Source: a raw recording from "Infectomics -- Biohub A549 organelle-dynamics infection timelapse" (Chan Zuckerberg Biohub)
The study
The archive films live A549 human lung adenocarcinoma cells carrying fluorescent reporters, in 3D over time on a combined label-free and light-sheet microscope, uninfected or infected with Zika or dengue virus. With this marker there are 30 fields labelled dengue and 6 labelled uninfected.

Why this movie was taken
It is one field of that collection, well D4, labelled dengue virus, MOI 5; it was not chosen for what it shows and may be uneventful. Left: fluorescence, green = SEC61B (endoplasmic reticulum), magenta = pAL40 (viral infection reporter). From general knowledge, not the record, such flavivirus sensors are anchored in the endoplasmic reticulum and move into the nucleus once the viral protease cuts them. Right: label-free phase of the same field, one plane. 67 frames, 30 min apart, 3 to 36 h after infection (taking the archive's 'hours post perturbation' as the first frame); 0.227 µm per pixel. Frames 8 and 55 are empty (black); frame 3 lacks green and phase. Fluorescence is a projection that may not span the whole cell depth, shown with gamma 0.7; the brightest parts can saturate. Bleaching, drift and focus are uncorrected. Wells of rows C and D look unlike each other whatever their label, so comparisons between them are uncertain.

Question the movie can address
Do the distribution of the infection reporter, the endoplasmic reticulum and the shape of the cells change over this period, and if so when and in which cells?

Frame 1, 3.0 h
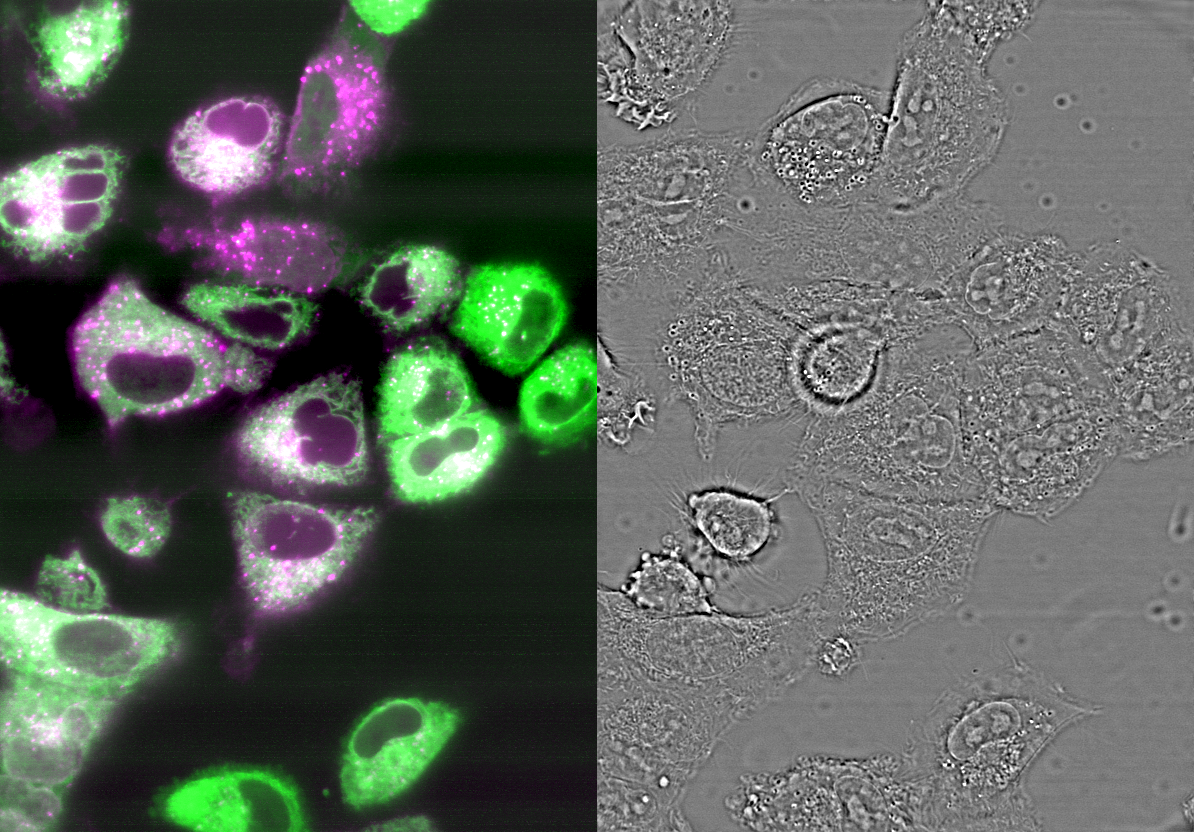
These A549 lung carcinoma cells carry SEC61B, part of the ER translocon, which outlines the nuclear envelope and the reticulum continuous with it, where membrane and secretory proteins are made. Dengue depends on this organelle: in other work, its RNA is released from endosomes and translated at the ER into a polyprotein, which the viral NS2B-NS3 protease helps cut, and replication then remodels ER membranes. The pAL40 reporter should register that protease by moving from ER to nucleus, so the experiment asks which cells make the switch, and what their ER and shape do around it.

At 3 h the cells are mostly spread and attached, with nucleoli visible in phase and a few rounded cells among them. Their ER is a fine network, dense beside the nucleus, and it lines deep clefts in several lobed nuclei. Expression varies widely: some cells are rich in SEC61B, while two neighbours have little and show the reporter mainly in puncta, perhaps lysosomes or aggregates. Elsewhere the reporter largely overlaps the ER, yet several nuclei already hold a weak, even signal. Substantial viral protease is unlikely this early, so this is probably baseline leakage or out-of-focus light, and infection must be judged as a rise within each cell.

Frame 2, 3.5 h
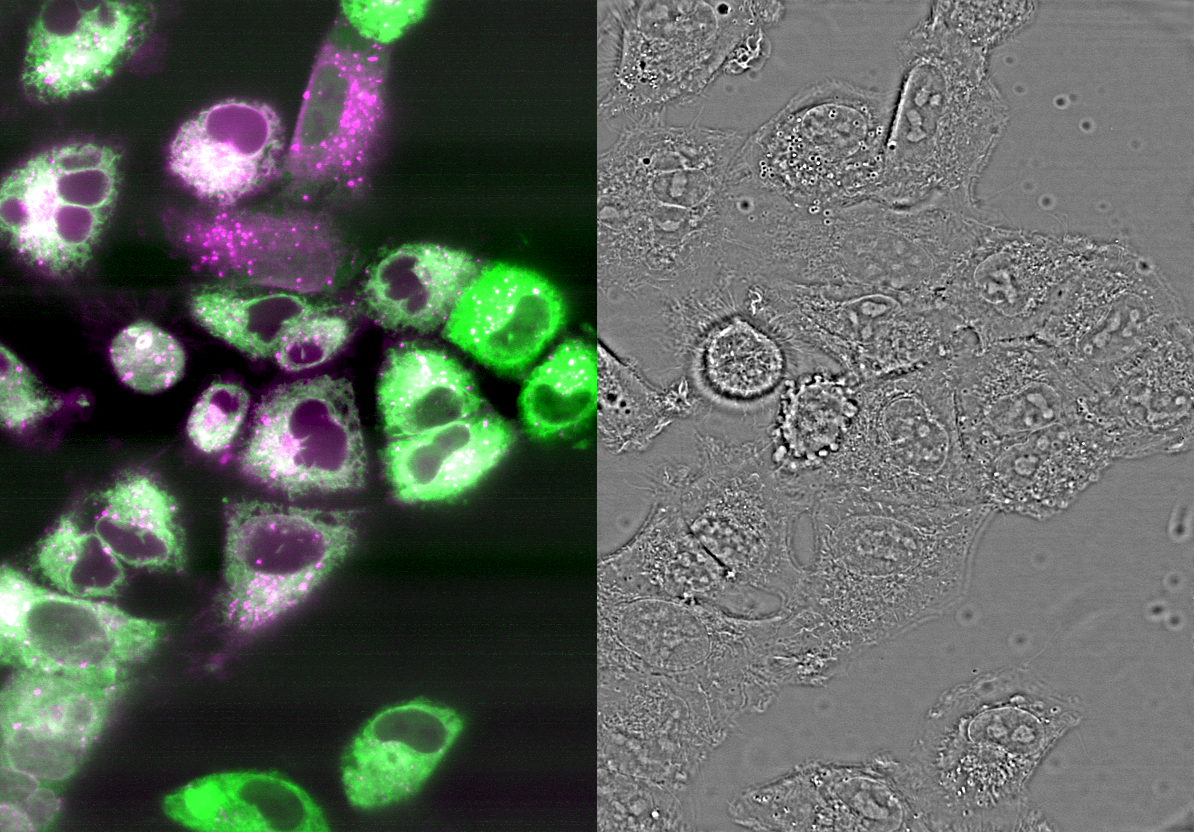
The cells are still cycling, and division rather than infection probably explains most of this interval. The broad, spread cell left of centre appears to have rounded up: it has drawn in to a near-sphere trailing fine retraction fibres, its clear nuclear outline is gone, and the reporter and SEC61B fill it almost evenly apart from puncta and a bright ring-like membrane. That fits entry into mitosis, when the nuclear envelope breaks down into the ER, though dying cells also round up.

Lower left, the two rounded cells have flattened side by side, each now with an ER-outlined nucleus facing the other, as expected of sisters respreading after mitosis. Two small cells near the centre, one blebbing, may be daughters of the earlier round cell there, but the link is not seen.

No interphase nucleus clearly gains reporter. Mitosis could mix reporter into the nuclear space without viral protease, so later nuclear signal needs checking against recent division.

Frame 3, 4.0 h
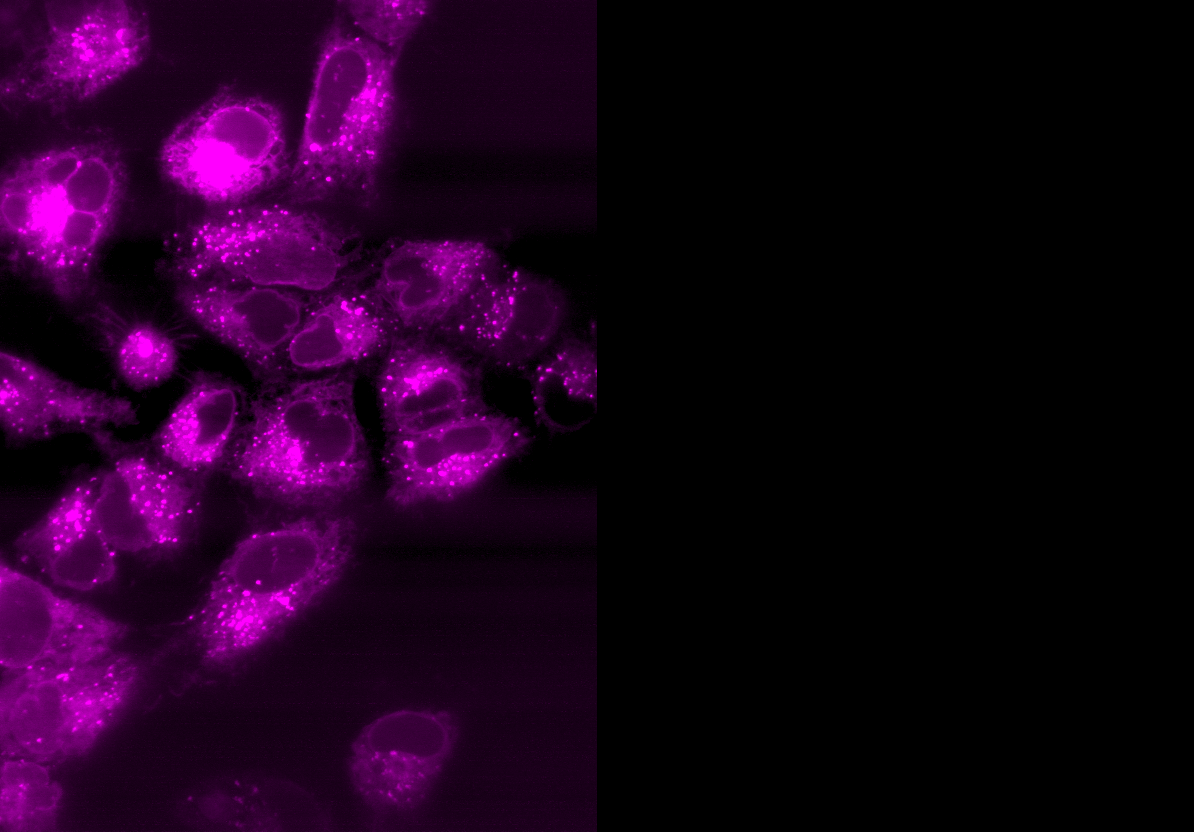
The reporter is still mainly held in membranes, with no convincing shift into nuclei. With SEC61B and phase missing, it alone traces nuclear envelopes and a peripheral meshwork, supporting ER anchoring. This includes the puncta-rich neighbours poor in SEC61B, so their reporter is not confined to puncta as the first note implied. In a few cells it is densest in a mass filling the nuclear hollow, probably crowded ER or Golgi near the centrosome. The even nuclear signal in those cells was already present at 3.5 h.

The two small central cells are spreading and their nuclei have enlarged, with smoother reporter-lined envelopes. This strengthens the idea that they are early-G1 daughters importing protein and decondensing chromatin, and argues that the earlier blebbing was not death. The round cell stays round on its retraction fibres, without a visible division, so mitosis remains unproven. The left-edge cell has extended its protrusion toward it, consistent with ordinary motility.

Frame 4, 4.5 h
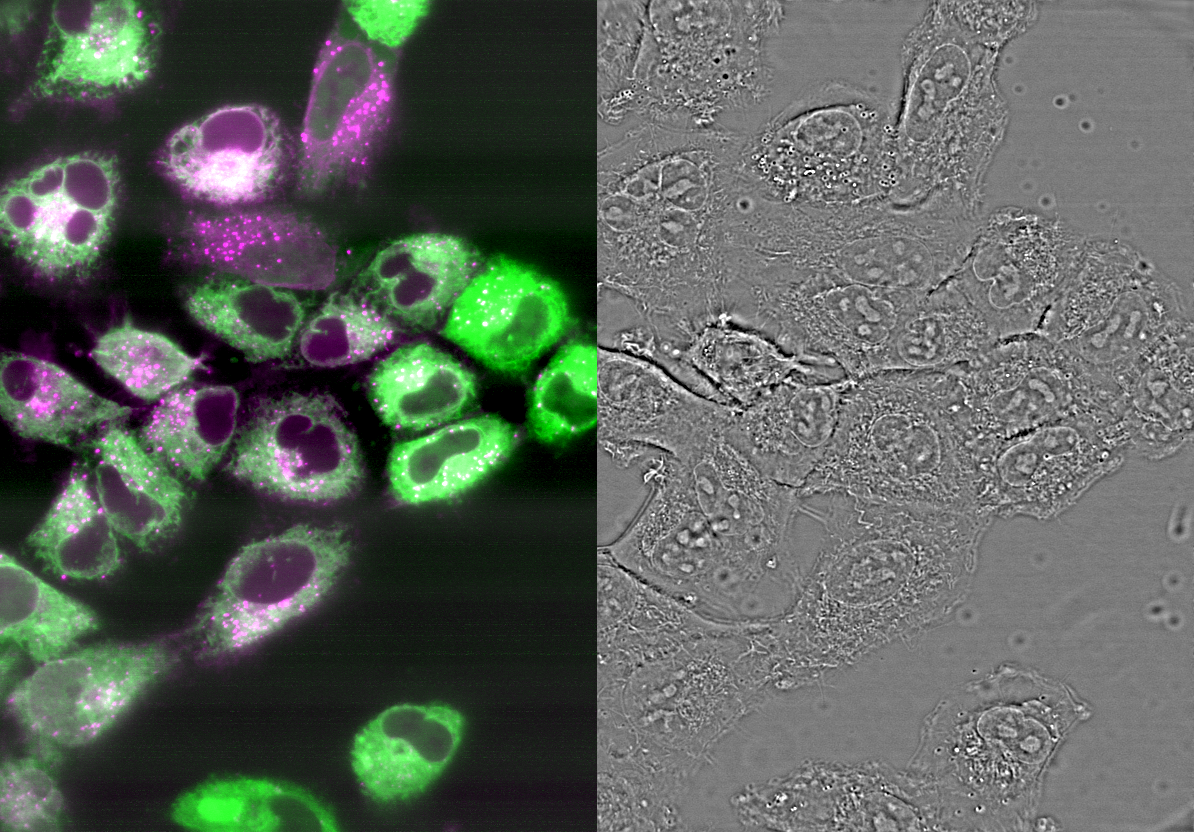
The round cell has re-adhered as what looks like one tapered spindle, with pointed attachments at its ends and SEC61B drawn into streaks along its length. Mitosis remains the likeliest reason for its rounding: it sat on retraction fibres, lost its nuclear outline, and still shows no clear nucleus in the projection. Phase shows no second daughter beside it, so division would need a sister stacked above or below, or a failed cytokinesis; a temporary loss of adhesion is not excluded. Its respreading argues against death. The neighbour at the left edge has moved inward, bringing its nucleus into view and narrowing the gap between them.

With SEC61B back, the reporter-dense masses beside the lobed nucleus and in the upper cell prove rich in SEC61B too, favouring crowded ER over Golgi alone, although saturation limits this. Many puncta elsewhere carry little SEC61B, so that reporter has probably left the ER, perhaps for lysosomes. Nuclei show no convincing reporter gain, so there is still no sign of protease activity.

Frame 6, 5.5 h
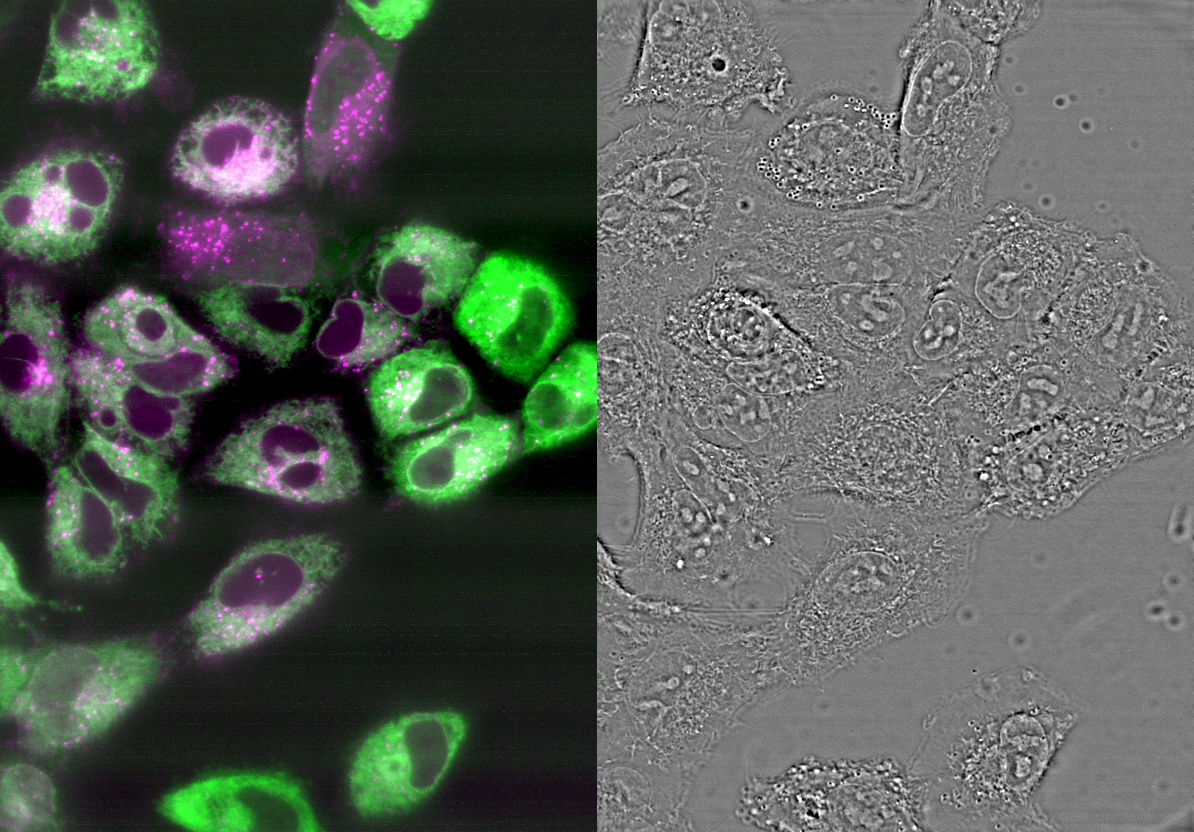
The cell that rounded up has flattened, and where it had one nucleus at 3.0 h there are now two ER-lined compartments, so it probably passed through mitosis. From 5.0 h the small round one sits inside a complete shell of SEC61B and reporter, with a thin dark gap before the surrounding ER and a closed outline in phase, while a larger, paler one is pressed against its side. That geometry fits one cell or sister sunk into another, as described for mitosis-linked entosis (PMC5505699), at least as well as a failed cytokinesis leaving two nuclei; without a chromosome or plasma-membrane marker neither is proven. The neighbour pressed against it also shows a small ER-ringed compartment beside its main nucleus, perhaps a micronucleus.

In the central cell, the nuclear cleft becomes a band of ER and puncta between two lobes, showing how readily these nuclei deform or turn. The left-edge cell has withdrawn its protrusion and lengthened along another axis.

The paler compartment holds slightly more reporter than adjacent nuclei, but overlying ER or mixing in mitosis could account for that. No other nucleus convincingly gains reporter, so protease activity remains undetected.

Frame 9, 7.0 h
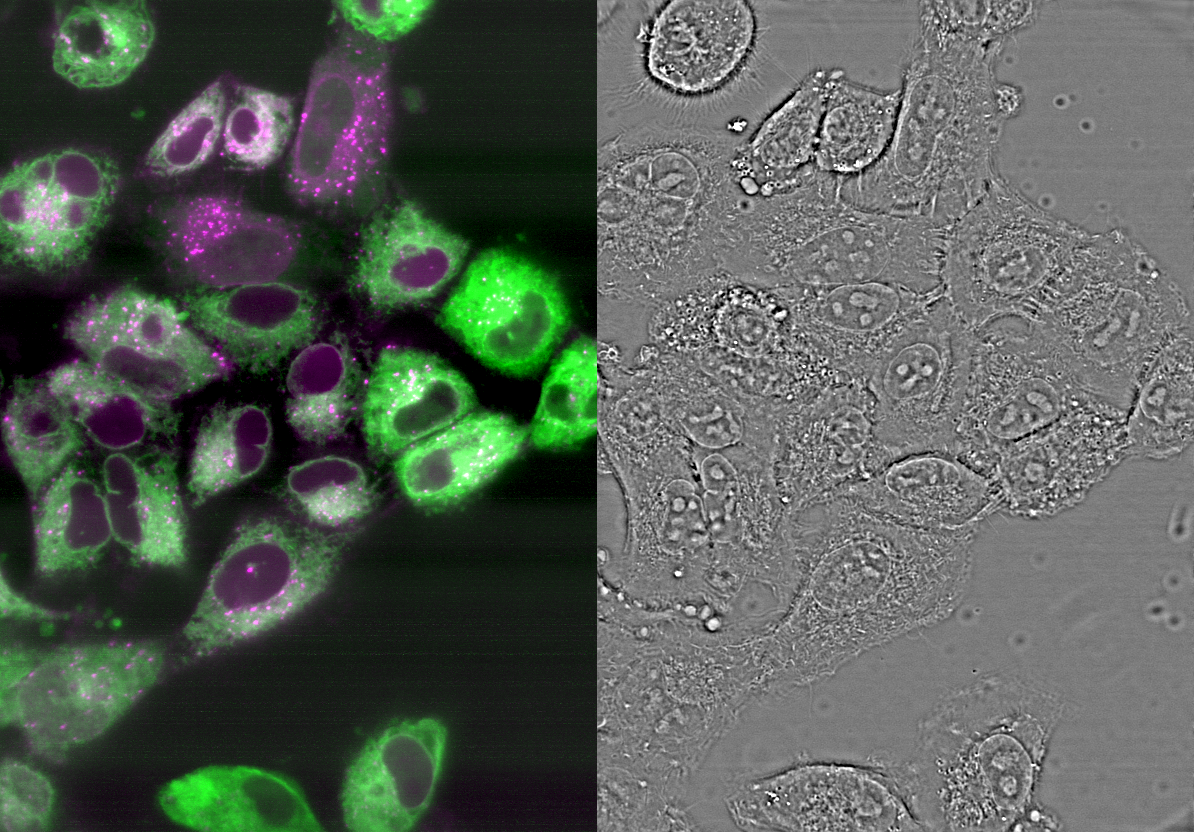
Cell division drives this interval. By 6.0 h the central cell with the cleft nucleus has rounded on retraction fibres, its nuclear envelope gone and its ER and reporter puncta surrounding a dark central zone that probably holds the chromosomes. By 7.0 h two smaller cells replace it, each with a new ER-lined nucleus and ER massed to one side. The reporter-rich upper cell goes from spread to two adjoining daughters over the same final hour. The upper-left cell is now round, with rod-like bodies in phase and ER around a central clearing, so it is probably in mitosis. The left-edge cell also rounds at 6.0 h, then flattens; any sister may lie outside the field.

The new nuclei remain reporter-poor, weakening my concern that mitotic mixing alone would leave a lasting nuclear signal. The neighbour's small compartment is no longer visible, so the micronucleus reading is less secure. One interphase cell stands out: beside the SEC61B-rich cell at the right, nuclear reporter roughly doubles between 5.5 and 7.0 h without division. That may be the first protease response, but it must persist to count. The other cells keep cycling despite the dengue label.

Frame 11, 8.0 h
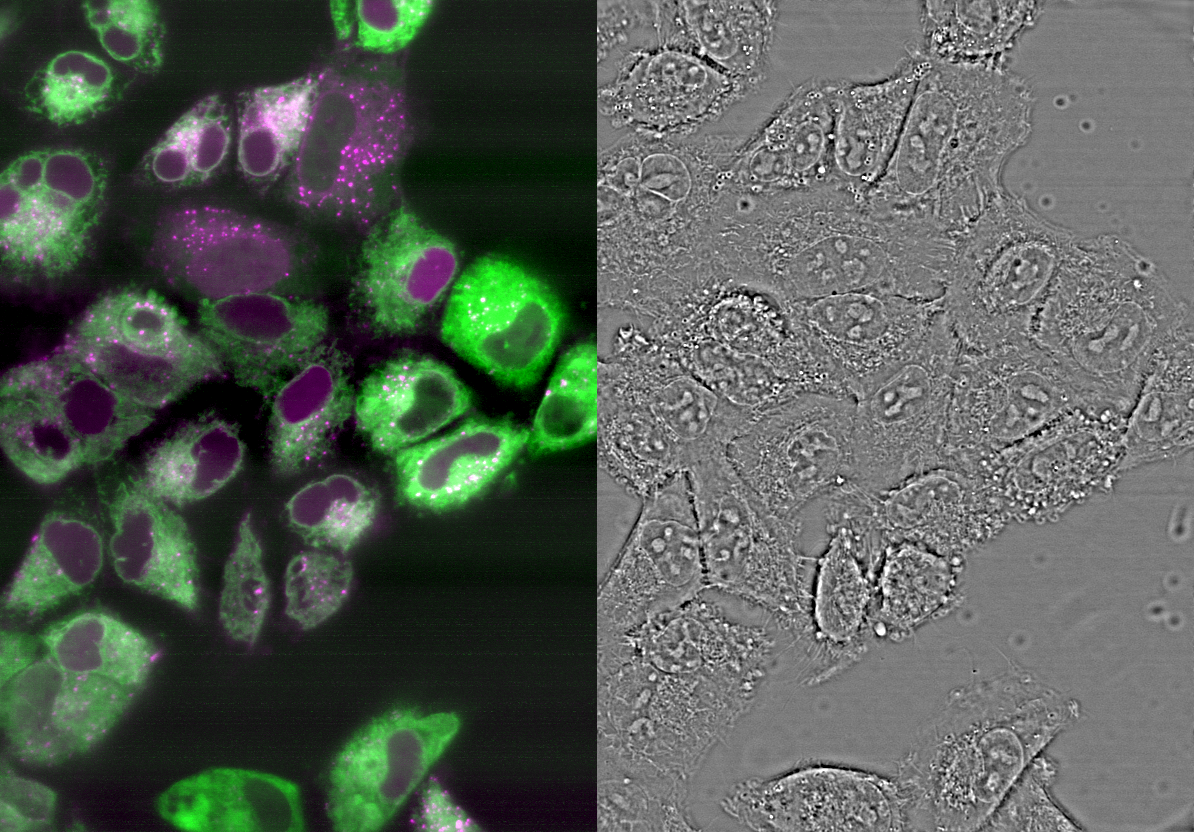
The reporter is moving into nuclei. In the cell next to the SEC61B-rich one at the right, the rise that began before 7.0 h continues by about half again to 8.0 h, while the surrounding ER loses reporter relative to SEC61B. That opposite change fits viral protease releasing it from the membrane, making this the first candidate response; another ER-anchored dengue protease reporter also began to enter nuclei at about 8 h after infection (PMC9640912). The cell did not divide over this hour, so mitotic mixing is unlikely. Its nucleus also becomes more compact and smoother, so refocusing could contribute, and the signal must persist. The central cell below starts the same shift more weakly, its nucleus overtaking its own ER by 8.0 h.

Division continues alongside. The round upper-left cell has become two daughters by 7.5 h, confirming its mitosis. The spread cell below the central group loses its nuclear outline and nucleoli by 7.5 h, with ER folded around dark, irregular zones that are probably chromosomes. By 8.0 h two small cells replace it, with ER around irregular, probably re-forming nuclei. It was still broad and angular at 7.5 h, so rounding was brief or incomplete.

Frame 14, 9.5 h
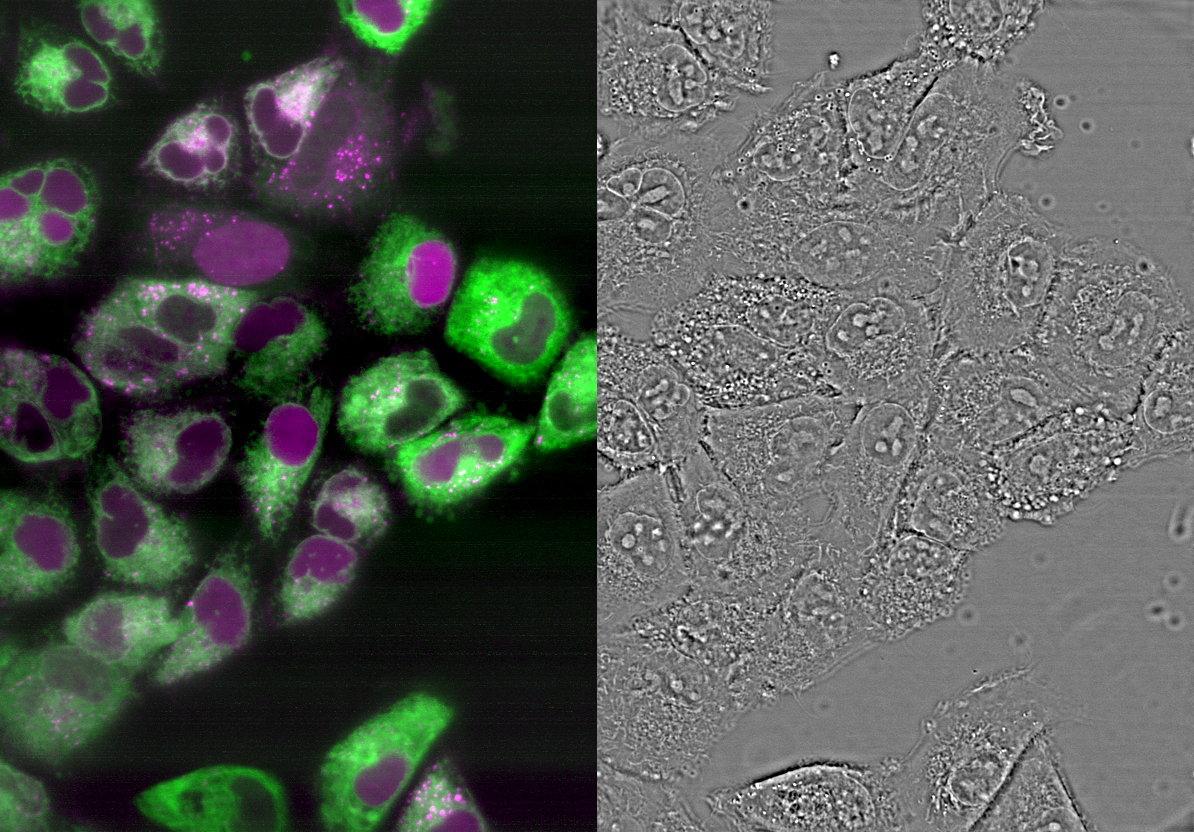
The nuclear reporter response now persists and spreads. The first candidate beside the SEC61B-rich cell keeps gaining nuclear reporter through 9.5 h, which makes brief refocusing an unlikely explanation. The central cell below it follows: its nucleus brightens at each step and becomes round and smooth, without dividing. The SEC61B-poor cell with puncta also fills its nucleus, while its similar upper neighbour stays dim, so a field-wide brightness change cannot explain it. Viral protease freeing reporter for import probably can, though uncleaved leakage or nuclear reshaping may contribute. Their ER remains reticular, without obvious collapse.

The latest daughters rebuild their nuclei, first folded and lobed, then fuller by 9.5 h. Reporter rises in them too, but reassembly and import make this weaker evidence of infection.

Where the concentric membranes were, the rings open out by 9.0 h and two nuclei lie side by side in one broad patch of ER. A boundary line visible in phase runs between them, so two closely apposed or nested cells remain as likely as one binucleate cell.

